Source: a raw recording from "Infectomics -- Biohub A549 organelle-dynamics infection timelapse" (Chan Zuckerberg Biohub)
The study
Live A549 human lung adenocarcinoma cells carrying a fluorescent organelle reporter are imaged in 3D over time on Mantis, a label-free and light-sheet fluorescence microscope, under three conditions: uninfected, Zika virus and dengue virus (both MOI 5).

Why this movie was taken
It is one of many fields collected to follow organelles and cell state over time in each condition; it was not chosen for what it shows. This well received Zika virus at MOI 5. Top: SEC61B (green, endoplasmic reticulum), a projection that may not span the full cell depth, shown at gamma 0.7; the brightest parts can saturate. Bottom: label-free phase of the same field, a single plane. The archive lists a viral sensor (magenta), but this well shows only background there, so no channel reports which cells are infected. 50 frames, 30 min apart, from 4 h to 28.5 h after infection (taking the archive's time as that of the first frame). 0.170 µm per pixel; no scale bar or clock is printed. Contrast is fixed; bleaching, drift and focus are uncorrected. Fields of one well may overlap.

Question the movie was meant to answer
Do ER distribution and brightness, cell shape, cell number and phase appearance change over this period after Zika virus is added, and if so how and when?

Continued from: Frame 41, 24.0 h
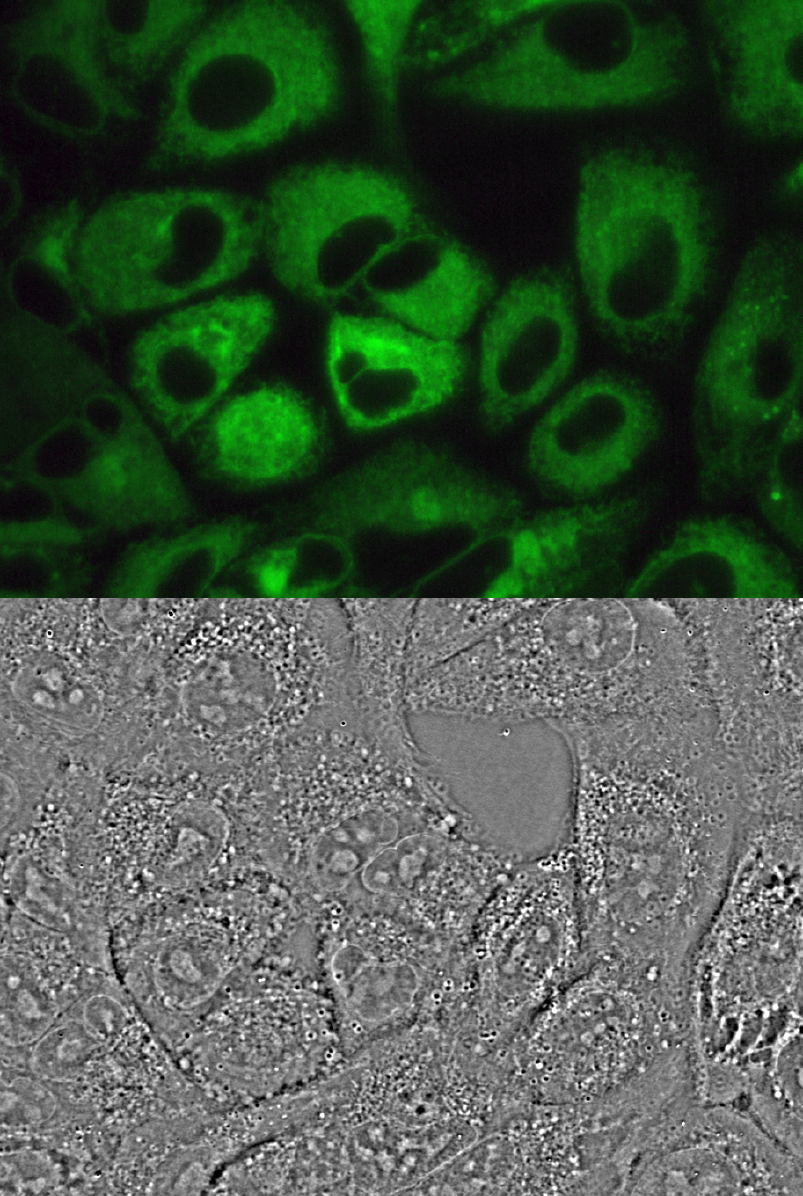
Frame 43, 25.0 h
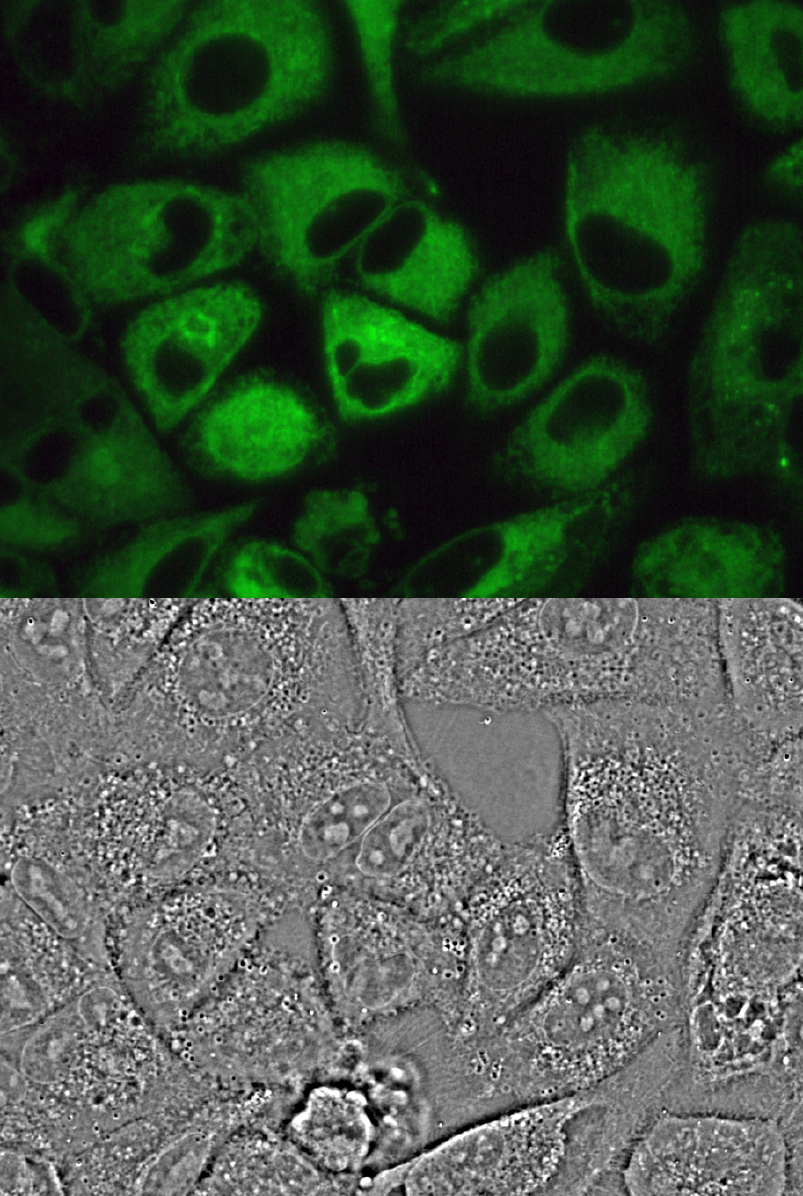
The flat, dim cell below the compact daughters collapses, giving this record its first strong candidate for cell death, most likely apoptosis. At 24.5 h it is still spread. By 25 h it has shrunk to a refractile core about 11 µm wide with clustered blebs, exposing striated substrate. Its ER breaks into coarse lobes, with separate ER-containing fragments beside them and no clear nucleus. Caspase-driven actomyosin contraction could cause this. Blebbing at the end of division remains possible, since an earlier knobbly body recovered, but detached fragments make it less likely. This is the cell whose juxtanuclear ER had been gathered since about 13 h, so Zika remodelling may have preceded its death, but light damage or ordinary turnover could each be responsible.

At the upper right edge another cell rounds by 24.5 h, with retraction fibres and a smooth bright margin, and by 25 h has flattened with an ER-bounded nucleus in view. Mitosis is likely, though a second daughter, if any, lies outside the field.

The cell at the lower right loses its nuclear hollow by 25 h as its ER becomes mottled and its margin contracts, perhaps entering mitosis. The right-edge cell stays spread and keeps its large compartments. Other cells keep continuous ER, so the collapse is isolated.

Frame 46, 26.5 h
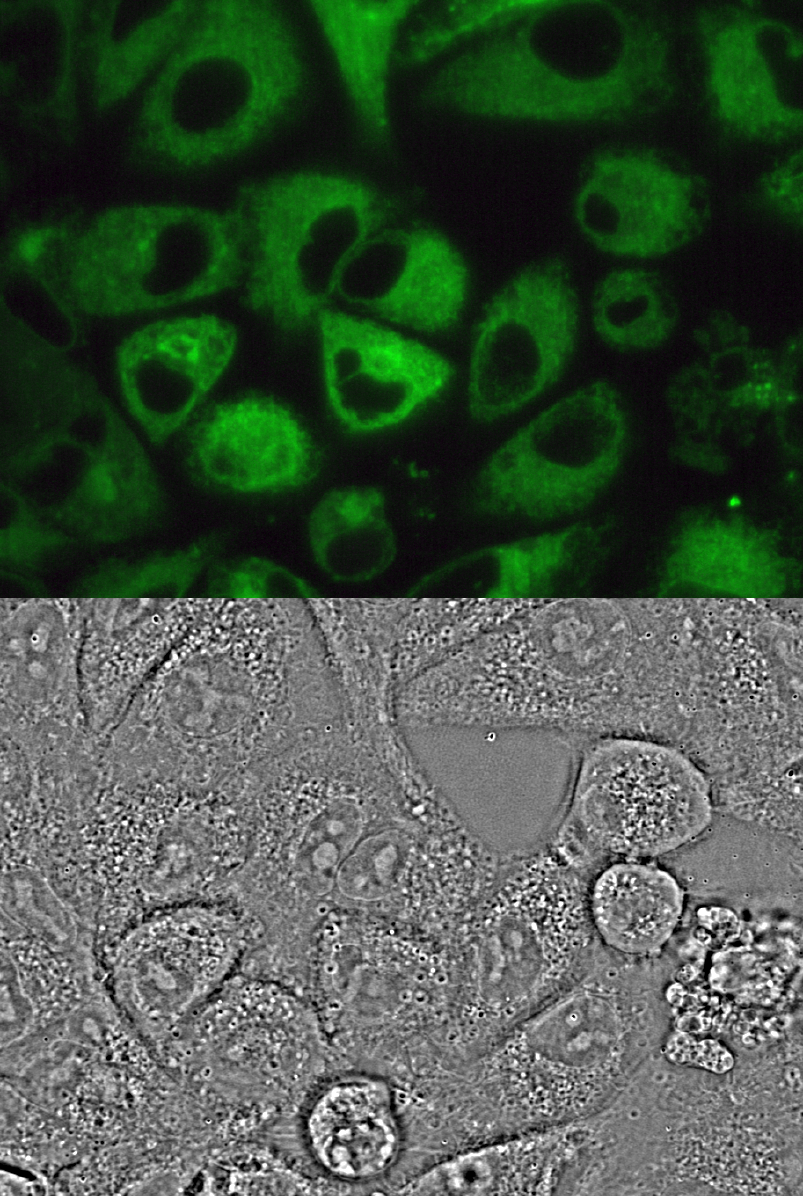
The granular cell beside the upper gap most likely divides, while the right-edge cell collapses and probably dies. The first stays spread to 25.5 h, rounds to about 21 by 25 µm by 26 h, with retraction fibres, and becomes two bodies by 26.5 h. Each has a small ER-bounded hollow, as expected of reforming nuclei. The upper one is larger, perhaps because it is already respreading, though unequal cleavage is possible.

The right-edge cell is still spread at 25.5 h, but by 26 h it has shattered into refractile blebs, some ER-rimmed and hollow, around a nucleus whose envelope is still outlined; by 26.5 h its ER is scattered, dim lobes. Apoptosis fits; the large compartments it carried beforehand also allow the ER-derived vacuolar death reported for Zika elsewhere [PMC6971992], but infection is unknown.

The first death candidate sheds ER-containing fragments and rounds to about 13 µm. Its ER gathers beside one large thin-rimmed clearing, nucleus or swollen compartment, and it never respreads, favouring death. The lower-right cell remains flat, so the suspected mitotic entry is not supported. Other cells keep continuous ER.

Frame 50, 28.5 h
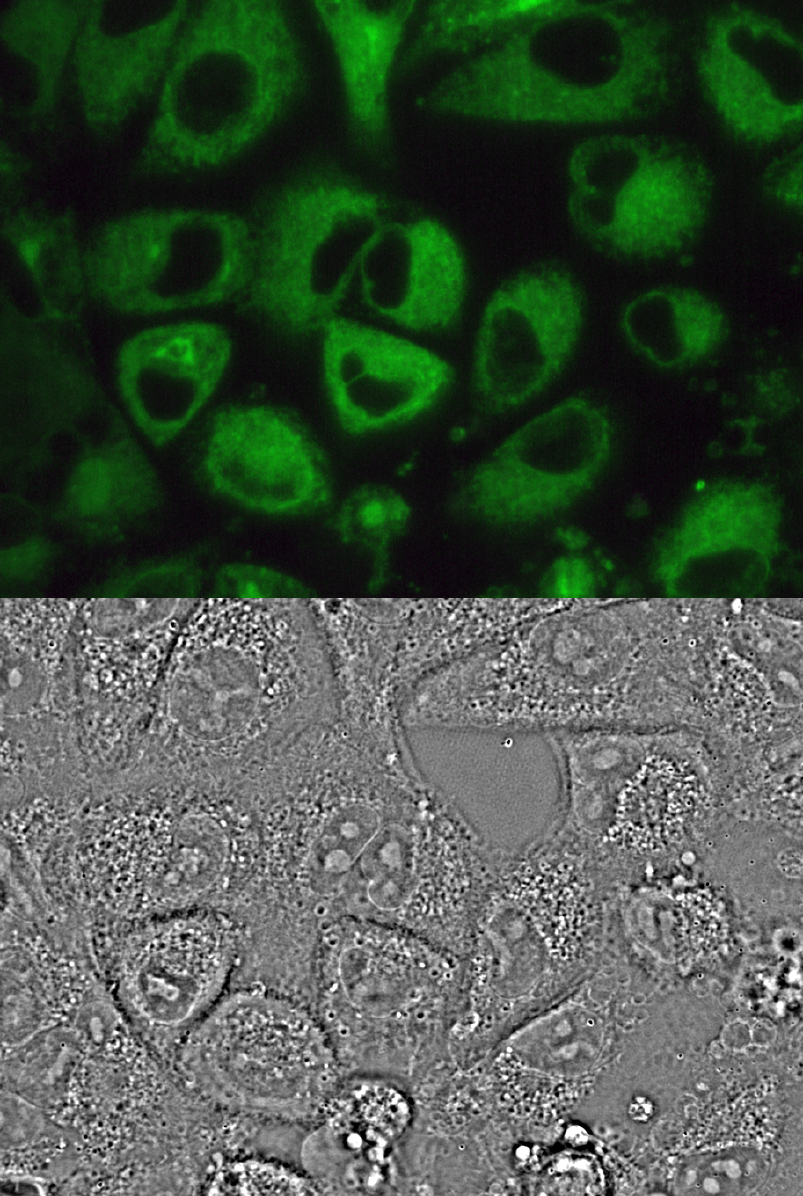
A third cell collapses, most likely by apoptosis, while the newest daughters re-enter interphase. The dying cell, at the lower edge, keeps an ER-bounded nucleus and flat cytoplasm at 27 h, but by 27.5 h it has become a cluster of blebs with dim, broken ER. The first dying cell loses its large clearing by 28 h, leaving a small dense ER core beside a smooth bleb, so that compartment probably ruptured or deflated. The right-edge cell is reduced to faint ER-rimmed remnants, supporting death.

The upper new daughter flattens by 27 h around a bilobed nucleus; the lower is slower, its ER-bounded nucleus enlarging from 27.5 to 28.5 h. A thin ER-marked strand joins them at 28 h, beside a bright dot in phase, so abscission at the midbody is probably still incomplete. Neither nucleus clearly faces its sister, so that arrangement is not universal. The lower daughter of the first division keeps a ring of dense ER beside her nucleus.

Other survivors keep continuous ER, so no field-wide collapse occurs. Three likely deaths clustered after 24.5 h could reflect late Zika damage: two other fields of this well also shed blebbing cells late, while three fields of one uninfected well show no comparable shattering. Without an infection readout, chance and well-to-well differences remain possible.

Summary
These A549 cells keep a continuous ER, marked by the translocon subunit SEC61B, that joins the nuclear envelope and follows cell shape: it enters new protrusions, gathers into thick profiles at mitosis and re-encloses nuclei afterwards. In other work, Zika makes its polyprotein and copies its RNA on this organelle.

From 4 to 8 h, cells crawl, spread and ruffle. From 8.5 h, about nine cells divide, some only probably: at 8.5–9, 13.5–14, 15–15.5, 16.5–17, 17.5–18, 21–21.5, 22–23 (two cells) and 26–26.5 h; a tenth may divide at the field edge at 24.5–25 h. Rounding, loss of the nuclear outline and separation usually take under an hour; daughters then flatten and their nuclei enlarge, at differing speeds. Division and inward migration turn a sparse group into a nearly continuous sheet with a small gap. A few cells gather dense ER beside the nucleus, one from about 13 h and others from about 20 h. After 24.5 h, three cells collapse into blebs with broken ER, most likely dying, one of them after filling with large vacuole-like compartments. Survivors retain reticular ER at 28.5 h.

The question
Partly answered. ER distribution, cell shape and number all change, mainly through migration, spreading and mitosis. Cell number in view rises, helped by immigration and drift. Lacy peripheral ER fades and returns in many cells together (7–8, 20.5 and 24 h), fitting changes of optical section. ER brightness falls by nearly 30% and phase becomes more granular; three fields of one uninfected well dim by about 20–25% and also grow more granular, so neither change points to Zika. Two changes remain candidate Zika effects: compact juxtanuclear ER masses, and the isolated collapses at 25–28.5 h. Both also occur in two other fields of this well and are rare or unrecognized in those uninfected fields, but one well per condition and no infection readout cannot establish cause.

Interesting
First, ER gathers beside the nucleus in a few cells: the flat cell that later dies, with ER around a dark granule by 17.5–21.5 h, and a daughter of the first division, as coarse strands and then a ring. Zika concentrates ER into perinuclear replication compartments from about 16 h in other cells [PMC10754076]; the flat cell's patch starts earlier. The gathering is clear, its viral cause a guess; staining viral dsRNA or NS3 in the same cells would test it.

Second, a binucleate or deeply lobed cell divides at 22.5–23 h into two daughters with one nuclear profile each. If binucleate, it probably pooled both chromosome sets on one spindle, a route to polyploid daughters. Uninfected fields also contain apparently binucleate cells, so the state need not reflect Zika. The division is clear; the binucleate state is moderately likely. Live DNA and tubulin labels with DNA-content measurement would test it.

Third, sister nuclei often sit on facing sides with ER beyond them (12, 16.5, 17 and 20.5 h), though not after the 26.5 h division. Old spindle-pole centrosomes may hold ER away from the new border. The pattern is fairly clear, the cause a guess; labelled centrosomes and brief microtubule depolymerization would test it.

